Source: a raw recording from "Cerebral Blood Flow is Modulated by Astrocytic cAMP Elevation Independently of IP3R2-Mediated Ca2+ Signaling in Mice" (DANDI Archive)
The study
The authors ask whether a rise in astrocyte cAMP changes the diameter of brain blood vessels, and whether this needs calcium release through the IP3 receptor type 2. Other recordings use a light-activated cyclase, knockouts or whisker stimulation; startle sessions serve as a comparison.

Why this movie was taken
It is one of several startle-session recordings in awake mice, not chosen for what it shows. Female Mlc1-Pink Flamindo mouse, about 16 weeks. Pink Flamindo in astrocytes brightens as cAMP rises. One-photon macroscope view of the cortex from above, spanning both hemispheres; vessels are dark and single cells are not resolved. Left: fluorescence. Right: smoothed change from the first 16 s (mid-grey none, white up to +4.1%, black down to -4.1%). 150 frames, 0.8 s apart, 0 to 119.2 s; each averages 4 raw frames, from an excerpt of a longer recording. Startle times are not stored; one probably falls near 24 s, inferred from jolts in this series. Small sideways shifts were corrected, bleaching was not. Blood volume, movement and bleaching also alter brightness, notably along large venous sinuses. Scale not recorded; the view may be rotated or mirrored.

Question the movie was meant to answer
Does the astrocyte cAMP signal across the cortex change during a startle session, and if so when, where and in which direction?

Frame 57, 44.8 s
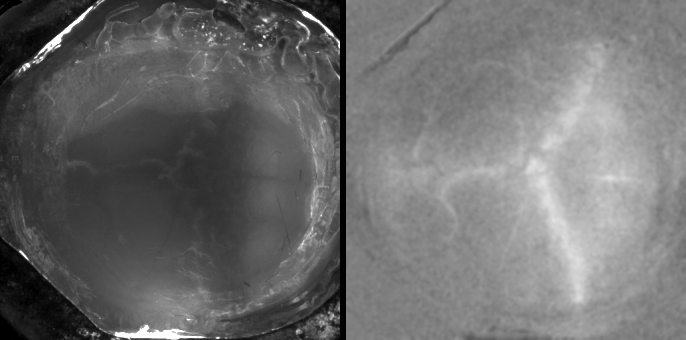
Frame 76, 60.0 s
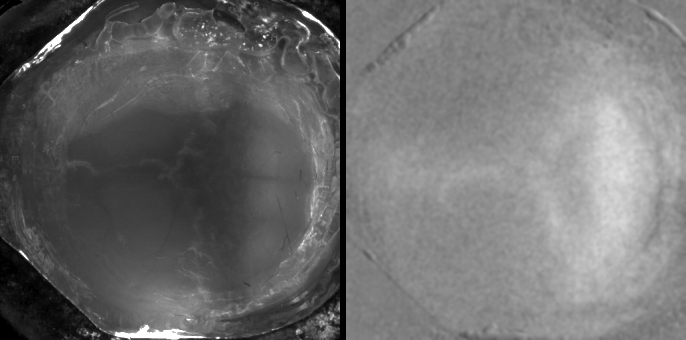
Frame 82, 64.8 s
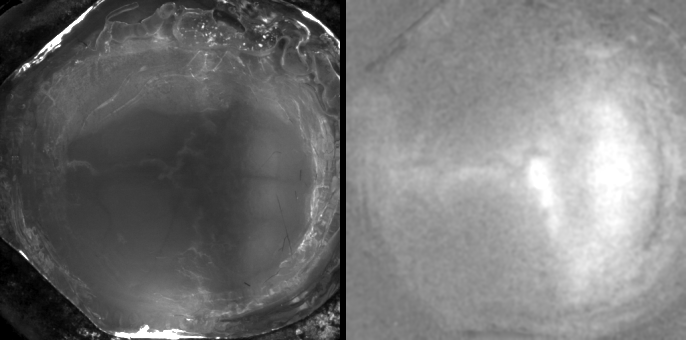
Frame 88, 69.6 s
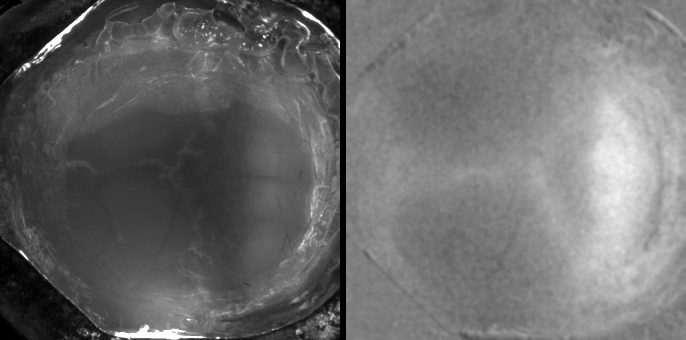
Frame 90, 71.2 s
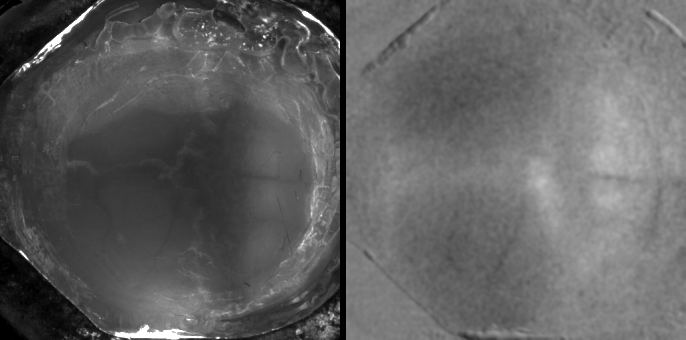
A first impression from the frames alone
Slow regional Pink Flamindo rise with a fixed border, outlasting the venous response. Seen: the tissue brightens from about 38 s. Once the sinuses fade (50 to 60 s, and again 84 to 103 s) it remains as a broad, non-vascular band. Its edge toward the confluence stays in place and matches the edge of the brighter resting tissue. Cortex and the pocket between the sinuses and the band stay near baseline. A fixed edge with no travelling front looks more like a tissue compartment responding as a whole than like diffusion or drainage. Established: MLC1 is strongly expressed in Bergmann glia, and noradrenaline can raise astrocyte cAMP over tens of seconds. Inference: Bergmann glia may accumulate cAMP where cortical astrocytes do not. Higher sensor expression, so less dilution by autofluorescence, or lasting capillary emptying could give the same band.

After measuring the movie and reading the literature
Startled mice: back of brain slowly brightens
After a probable startle, a red fluorescent sensor made in glial cells brightened slowly for about a minute or more over tissue that is probably the cerebellum in five of five mice, while the cerebral cortex in the same view changed little; whether this is the messenger cAMP, and whether the cortex carried enough sensor to respond, was not tested.

Five of five startle mice show the same thing: tissue behind the transverse sinuses, bright at rest and probably cerebellar cortex, brightens slowly and stays bright for about a minute or more, while cortex in the same view changes little. In a common window the difference from cortex is 0.58 to 2.09%. The cause is untested: there is no haemoglobin channel, pH control, cAMP-insensitive fluorophore or proof that cortex carries enough sensor.

In this movie the first seconds are vascular: the venous Y flashes and all tissue brightens, then dips. The band next climbs from baseline at about 38 s to +2.0% at 52 s and, apart from a second shared swing, stays near +2 to +3%. Its edge remains at the resting brightness step. In the other mice the two edges agree within 2 to 10 pixels. Shift, defocus and bleaching do not explain it.

Averaging four raw frames cannot create a minute-long regional rise. Excerpting could hide context: an earlier startle may precede the clip, but the pre-event slope is small. Light is summed over depth, so cell layers cannot be separated and vessels dilute into tissue. Startle time is inferred.

Blood is part of the signal. The vessel crossing the band is bright relative to its flanks between 44 and 58 s, and the band is more sensitive than cortex to shared transients. Later that vessel is darker than its flanks while the tissue is still about +2%, which is hard to obtain from emptying of blood. This test worked only here. Separation from the sinus is clear in four of five mice; in other3 the band is only 0.20% above it.

A glial sensor response is therefore the best account (inference), but Pink Flamindo also follows pH. Nor does the regional contrast prove different biology. Absolute change is 7 to 74 times cortex against a resting ratio of 1.6 to 2.6, too large for simple dilution, yet mostly autofluorescent cortex would give the same picture, and correlation with brightness within the band held in only three of five mice.

The nearest paper opened used this sensor in cortical astrocytes and found no detectable cAMP rise to an air-puff startle, which fits the quiet cortex. Bergmann glia are known to respond to arousal in calcium. What is left as new is a slow cerebellar sensor signal beside that quiet cortex. I found none in print, but could not read the source paper; its record describes a cortical study.

Decisive tests: an insensitive red reporter under the same promoter, haemoglobin reflectance, a pH probe, beta blockade, and a forced cAMP rise to show cortex can report.

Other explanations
1. Cortex has little sensor or is mostly autofluorescent, so the contrast maps expression. Not excluded; about 0.45 as the cause of the regional contrast, and compatible with true cerebellar cAMP. For: cortex is dimmer (about 950 units above the display floor) than skin/cement (about 1700); change edges lie near resting edges. Against simple dilution: resting signal 1.6-2.6 times cortex, absolute change 7-74 times, but the camera offset is guessed and the change-brightness lines cross zero at 1700-2270 units, between floor and cortex, so undecided.
2. Lasting fall in blood volume or haemoglobin absorption: about 0.2. For: the band's midline vessel is brighter than its flanks by 0.25-0.68% at 44-58 and 77-84 s, so part of the rise is probably vascular; other3 tracks its sinus closely; the band regresses on cortical transients with gain 1.25-1.69, so it is more haemodynamically sensitive. Against: late vessel, sinus and cortex return to baseline in main while the plateau stays.
3. Glial alkalinisation: 0.15-0.2; Pink Flamindo brightens with pH. Untested.
4. Motion, focus, bleaching, display: under 0.05. Other5 has a 0.28 px local shift, too small for a band-wide plateau.
5. Light spread from the sinus: under 0.05 late, as the pocket between is lower.
6. Slow drift unrelated to startle: under 0.1; pre-event slope -0.12 to +0.06% per 10 s, but no long unstimulated stretch exists.

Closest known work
Nearest: PMC6981284 (opened). Same sensor in awake mouse cortical astrocytes: air-puff startle gave no detectable cAMP, prolonged vigilance did. Left as new: the slow response behind the sinuses in the same view as a quiet cortex.
PMC7710743 (opened passages): vigilance drives noradrenaline-dependent Bergmann glia calcium; calcium, not cAMP.
PMC4488625 (opened passages): review; arousal activates Bergmann glia and cortical astrocytes together in calcium, whereas here the regions differ. Its primary source PMC4080721 was not readable.
PMC5544736 (opened passages): the sensor, its in vivo cortical use and pH sensitivity.
PMC13355343 (opened passages): noradrenaline raises cAMP in olfactory bulb astrocytes in slices without a measured pH change.
PMC2820553 (opened, no match for Mlc1 or adrenergic): the first reader's MLC1 statement stays unverified here.
PMC10487464 (opened passages): light-induced startle dilates arterioles in conscious mice, supporting a vascular share.

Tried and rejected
Regressing cortex and sinus out of the band left a slow residual in each movie, but its timing is contaminated by transients and clipping, and in other3 the residual peak was the early transient (27 s), so it is not used for onset. Change versus resting brightness within the band: r 0.80, 0.93, 0.71 in three mice but 0.02 in main and 0.13 in other3; undecided. Automatic vessel test in other movies: failed its positive control outside main. Quiet-sinus windows were chosen per movie, so a common window was added. Ten searches returned no in vivo cerebellar glial cAMP recording; that is not proof of absence.

